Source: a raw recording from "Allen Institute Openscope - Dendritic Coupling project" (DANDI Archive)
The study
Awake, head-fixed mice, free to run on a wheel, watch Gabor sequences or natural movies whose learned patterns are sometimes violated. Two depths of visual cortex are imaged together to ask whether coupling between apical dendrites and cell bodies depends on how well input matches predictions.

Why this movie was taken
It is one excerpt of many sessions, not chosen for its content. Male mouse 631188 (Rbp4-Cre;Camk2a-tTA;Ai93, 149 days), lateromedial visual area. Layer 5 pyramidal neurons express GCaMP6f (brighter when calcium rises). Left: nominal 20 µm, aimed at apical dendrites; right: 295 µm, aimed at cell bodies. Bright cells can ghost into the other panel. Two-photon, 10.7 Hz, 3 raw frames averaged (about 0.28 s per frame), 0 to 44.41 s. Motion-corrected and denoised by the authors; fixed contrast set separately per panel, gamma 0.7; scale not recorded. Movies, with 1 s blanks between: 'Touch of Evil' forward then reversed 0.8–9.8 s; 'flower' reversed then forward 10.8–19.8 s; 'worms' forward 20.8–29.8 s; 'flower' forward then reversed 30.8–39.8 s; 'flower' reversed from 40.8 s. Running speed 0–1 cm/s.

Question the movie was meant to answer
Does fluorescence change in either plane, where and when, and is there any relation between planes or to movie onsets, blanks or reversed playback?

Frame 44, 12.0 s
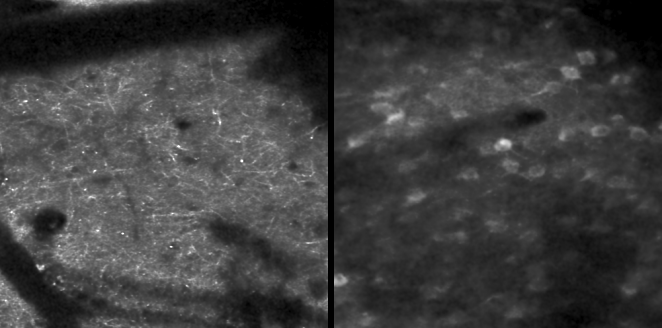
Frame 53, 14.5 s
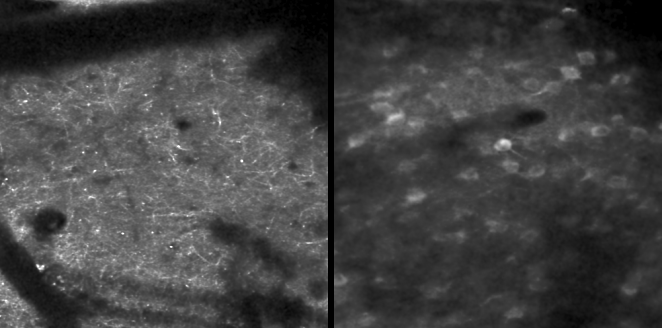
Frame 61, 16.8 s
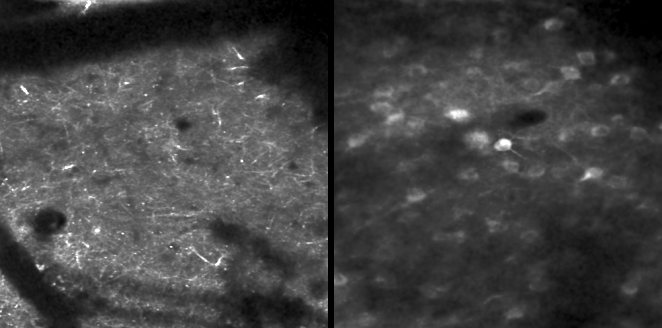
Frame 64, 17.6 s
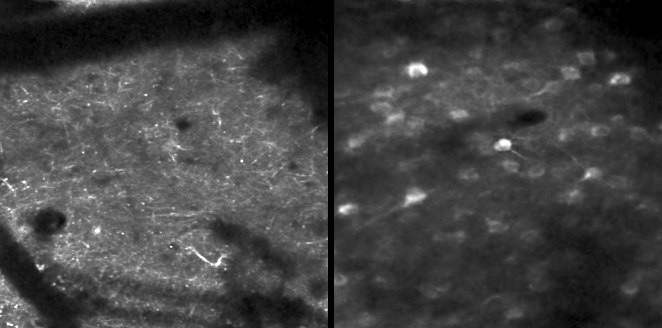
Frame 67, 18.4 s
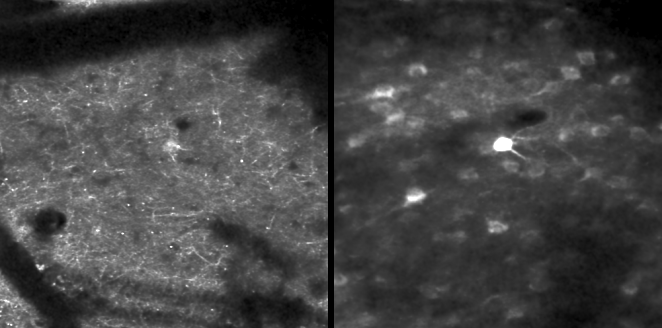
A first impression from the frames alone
One edge-cut soma fires soon after four successive movie onsets. Frames: my notes treated these as separate 'edge-cut soma' events, but the sheets at 12.0, 22.6, 32.1 and 41.6 s show a bright profile at the same edge position. The notes put the bursts at 12.0, about 22.1, 32.1 and 41.3 s. These are about 1.2, 1.3, 1.3 and 0.5 s after the onsets at 10.8, 20.8, 30.8 and 40.8 s. The clips and playback directions differ. No similar flash is visible in the sampled frames after the first onset at 0.8 s. Inference: this may be a delayed onset or blank-to-movie transition cell, or a cell driven by an arousal or eye-movement response to each onset. A lag near 1 s is long for a simple feedforward response, and the shorter last lag breaks the regularity. This is an exception to my summary's 'no consistent population response'. The match was picked after the fact from many cells.

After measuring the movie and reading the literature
One neuron fires after every movie start
In one 44-second clip from one mouse, a single deep-layer visual neuron at the image edge brightened about 0.5 to 1.3 seconds after all five film starts, twice only weakly, and once faintly at another time, but whether the films caused this was not tested.

What was not tested comes first. Cause is unknown: pupil, gaze and the rest of the session are not available here, and the blanks are of fixed length, so a response to movie start cannot be separated from one to the preceding offset. The replication that could be run failed: 0 of 3 other natural-movie clips contains a comparable cell.

What is seen is solid. One layer 5 soma, cut by the left edge of the deep plane, brightens after 5 of 5 movie starts. Three events are strong. The one at 12.0 s is weak, and the one at 2.0 s, missed by the first reader, is weaker still. Each has this soma's shape (leave-one-out r 0.95-0.99) and the same centre within about one pixel. Image shift never exceeds 0.10 px. Moved over 279 quiet, overlapping positions, the same template finds a comparable bump at one. Motion and neighbouring cells are excluded.

The timing is not exact. Peaks follow onset by 1.16-1.32 s four times and by 0.54 s the fifth time; amplitude varies about seven-fold. A sixth, small event at 37.15 s has the soma's shape (r 0.91) and is not near an onset. So 5 of 6 events follow onsets.

Statistics disagree in strength. Counting the sixth event and correcting over 54 cells, no shuffle in 1000 matched it at the onset window, and p is 0.01 over any phase. The coarser per-trial-maximum screen gives 0.015, and 0.10 over any phase. The match was picked after the fact. The other 53 ROIs follow at most one onset each.

The reading is uncertain. A sparse, variable-gain response to movie start or early content is my best guess, about even odds. Two starts recorded as reversed 'flower' differ in lag and gain, which disfavours a strict lock to content if both began on the same frame. Arousal or gaze remains possible, but companion cells are few: 0, 0, 2, 2 and 7 of 53, none exceptional. Coincidence is not excluded.

Projection is not involved. Averaging three raw frames blurs latency to about 0.28 s and clipping hides peak size, but neither can create onset timing; denoising could reshape the weak events; excerpting 44 s leaves room for a lucky run.

No source paper was found. The nearest opened paper, PMC8397750, shows sparse, timed, gain-variable movie responses in mouse V1. What remains new is one LM cell spanning onsets of different clips: a modest, single-cell case.

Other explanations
1. Onset-evoked arousal, orienting or gaze shift (about 20%). For: long, variable lag; mean deep-plane rise around 40.5-41 s. Against: companion cells within 0.45 s of the five events number 0, 0, 2, 2, 7 of 53, average at any time 2.2 and 95th percentile 9, so even the fifth is not exceptional. Running 0-1 cm/s; pupil and gaze untested.
2. Coincidence in a spontaneously active cell, picked after the fact (about 20%). For: one clip, five trials, off-window event, p 0.10 in one screen, no repeat in 3 clips. Against: p 0.01 or below in the event screens.
3. Response to the preceding blank/offset, or a roughly 10 s rhythm (about 10%). Fixed 1 s blanks cannot separate offset from onset; equal 10 s onset spacing cannot exclude a rhythm, though the last interval is 9.2 s and 37.15 s breaks it.
4. Lateral motion of an edge cell or different neighbours (<1%): excluded by shift at most 0.10 px, constant centroid and shape.

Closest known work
Nearest opened: PMC8397750 (passages): mouse V1 neurons respond to a repeated Touch of Evil clip, preceded by gray screen, in sparse episodes stable in time and variable in gain across weeks. Same: sparse, timed, variable-gain movie responses. Differs: V1, one clip, weeks. What is left as new: one L5 LM soma with events after five successive onsets of different clips, n = 1 cell.
PMC11933010 (passages): superior colliculus; most of the non-selective clusters respond transiently to all natural movies, attributed to receptive fields. Differs: midbrain, populations.
PMC10506534 (passages): saccade-responsive cells in Allen visual cortex, with an L5 LM example; Rbp4;Ai93 in the dataset. A rival mechanism; aligned to saccades.
PMC11787536 (passages): stimulus-non-specific omission signals in V1/LM, chiefly VIP cells. Differs: cell class and event.
PMC10860604 (passages): somata and dendrites, Gabors and flow.
PMC11289260 (abstract only): transient versus sustained V1 responses with locomotion.

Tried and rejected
Rejected: motion or several cells; onset response of the whole plane in this clip; repeat in other clips.
Inconclusive: left-panel ghost or tuft; same soma next day (wrong alignment in a check, corrected to 18 px; soma not identifiable).
Corrected: the first detector found only the 3 strong events; the template fit and uniform detector find all five. My earlier rough estimate of 7e-4 ignored the 37.15 s event and is replaced by the a check shuffles. My earlier statement that other structures join the fifth response is weakened: 7 of 53 companions is below the 95th percentile of 9.
Not runnable: full-session alignment, pupil and gaze, variable blank durations.
Processing: averaging 3 raw frames limits latency to about 0.28 s and could not create onset timing; author denoising could reshape weak events; contrast clipping hides true peaks; cutting a 44 s excerpt makes a chance run possible.

